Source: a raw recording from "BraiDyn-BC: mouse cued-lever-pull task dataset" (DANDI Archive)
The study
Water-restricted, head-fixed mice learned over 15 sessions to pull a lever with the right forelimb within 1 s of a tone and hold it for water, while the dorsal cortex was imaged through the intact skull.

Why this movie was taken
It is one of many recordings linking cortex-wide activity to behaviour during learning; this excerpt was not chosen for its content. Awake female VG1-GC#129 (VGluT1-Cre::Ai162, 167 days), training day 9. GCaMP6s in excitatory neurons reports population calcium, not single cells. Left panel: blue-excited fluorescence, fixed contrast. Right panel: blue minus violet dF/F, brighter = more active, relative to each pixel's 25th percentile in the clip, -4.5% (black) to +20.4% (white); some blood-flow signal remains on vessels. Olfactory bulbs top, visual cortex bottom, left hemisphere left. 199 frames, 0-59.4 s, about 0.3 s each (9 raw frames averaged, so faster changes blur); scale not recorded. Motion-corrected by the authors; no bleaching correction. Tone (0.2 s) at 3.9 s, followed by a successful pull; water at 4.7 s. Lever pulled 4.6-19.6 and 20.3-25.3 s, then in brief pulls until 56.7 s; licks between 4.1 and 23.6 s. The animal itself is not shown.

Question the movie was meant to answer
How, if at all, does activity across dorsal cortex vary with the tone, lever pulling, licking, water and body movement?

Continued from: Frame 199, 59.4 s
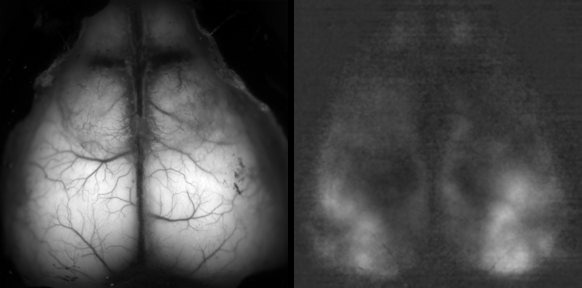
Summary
Excitatory populations across dorsal cortex work as coupled areas that repeatedly regroup within about a second, and much of this regrouping is tied to lever pulls. The rewarded pull raised forelimb somatosensory and adjoining motor cortex on both sides, more on the left (about 19% against 15% at 5.1 s), and the left excess lasted to about 7.5 s. Activity waned and returned during the hold as licking resumed (10.5-12.6 s), and lateral sensorimotor cortex fell around release (20.1 s). After the long pulls, 12 brief pulls shared an average order: retrosplenial cortex peaked in the frame of pull onset, M2 about 0.3 s later, limb somatosensory cortex about 0.6 s, and the olfactory bulbs about 0.9 s, by when M2 and retrosplenial cortex had dropped. The clearest examples were at 36.4, 41.5, 44.3, 50.2 and 56.5 s. Between pulls, areas could separate: visual cortex was active with M2 low at 47.7 s, and midline cortex was active with visual cortex deeply low at 54.9-55.5 s. The hemispheres usually changed together but often unequally. Shared thalamic, callosal and arousal drive probably couples them, while body and sensory input selects areas. Blood flow or brain motion may exaggerate some lows and broad rises.

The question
Partly. Lever pulls have the clearest link. Limb cortex was lowest about 0.3 s before a brief pull and rose by about 5% within 0.6 s after its onset, alike on both sides; matched random times rarely gave as large a swing. Retrosplenial cortex was already raised at onset, often with visual cortex (33.0, 40.5, 44.4, 56.4 s), which could be preparation, arousal or both; self-initiated pulls in another study were also preceded by activity in motor and limb cortex (PMC9671502). The left weighting at the rewarded pull fits the right forelimb, but it was absent at the first rewarded pull in two other sessions of this mouse. Body movement from the load sensor, averaged over 2 s, tracked limb cortex best (correlation about 0.76) and visual or retrosplenial cortex hardly at all. The tone's effect is unclear, because cortex was already rising at 3.6 s. Water and licking overlap the pull. Some changes, such as the left visual rise at 24.9 s and the shift toward visual cortex at 59.4 s, had no new pull or lick, and large swings also occur in another mouse that made no recorded pulls. Task events therefore explain only part of the activity. One rewarded trial cannot establish learning.

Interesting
1. Brief pulls mark a handover from midline to limb cortex and then the bulbs. The order of retrosplenial, limb and bulb peaks recurred in the same mouse's day 8 session and more weakly on day 4. This could be preparation followed by movement feedback, or a slow cortical rhythm that sets when the mouse moves. Confidence is moderate in the order at 0.3 s resolution and low in the cause. Test by aligning many pulls at full frame rate with limb and face video, and by silencing retrosplenial cortex.

2. Hindlimb-trunk cortex switches between focal activity (29.7, 38.1 s) and focal lows (44.1, 49.5, 55.5 s) that fill in around the next pull. The lows could mean active inhibition or lost body drive during stillness. Confidence is moderate that they are partly neuronal. Test with limb video, local electrophysiology, interneuron imaging and separate haemoglobin measurements.

3. The olfactory bulbs are low just before pulls and rise about 0.3-0.9 s after onset, trailing limb and face cortex by up to 0.3 s. Mitral and tufted cells lock to the sniff rhythm even without odour (PMC7378796), so breathing may change with each movement. Confidence is moderate for the pattern and low for the cause, with exceptions at 48.9 s (right bulb alone, early) and 53.3 s (little response). Test by recording breathing, whisking and pupil size.

4. Visual activity was often left-dominant (23.1-49.5 s) but right-weighted at 59.4 s, while frontal areas stayed more symmetric. Eye movement or independent spontaneous waves could explain this. Confidence is moderate in the asymmetry, low in the cause. Test with binocular eye tracking, darkness and callosal silencing.

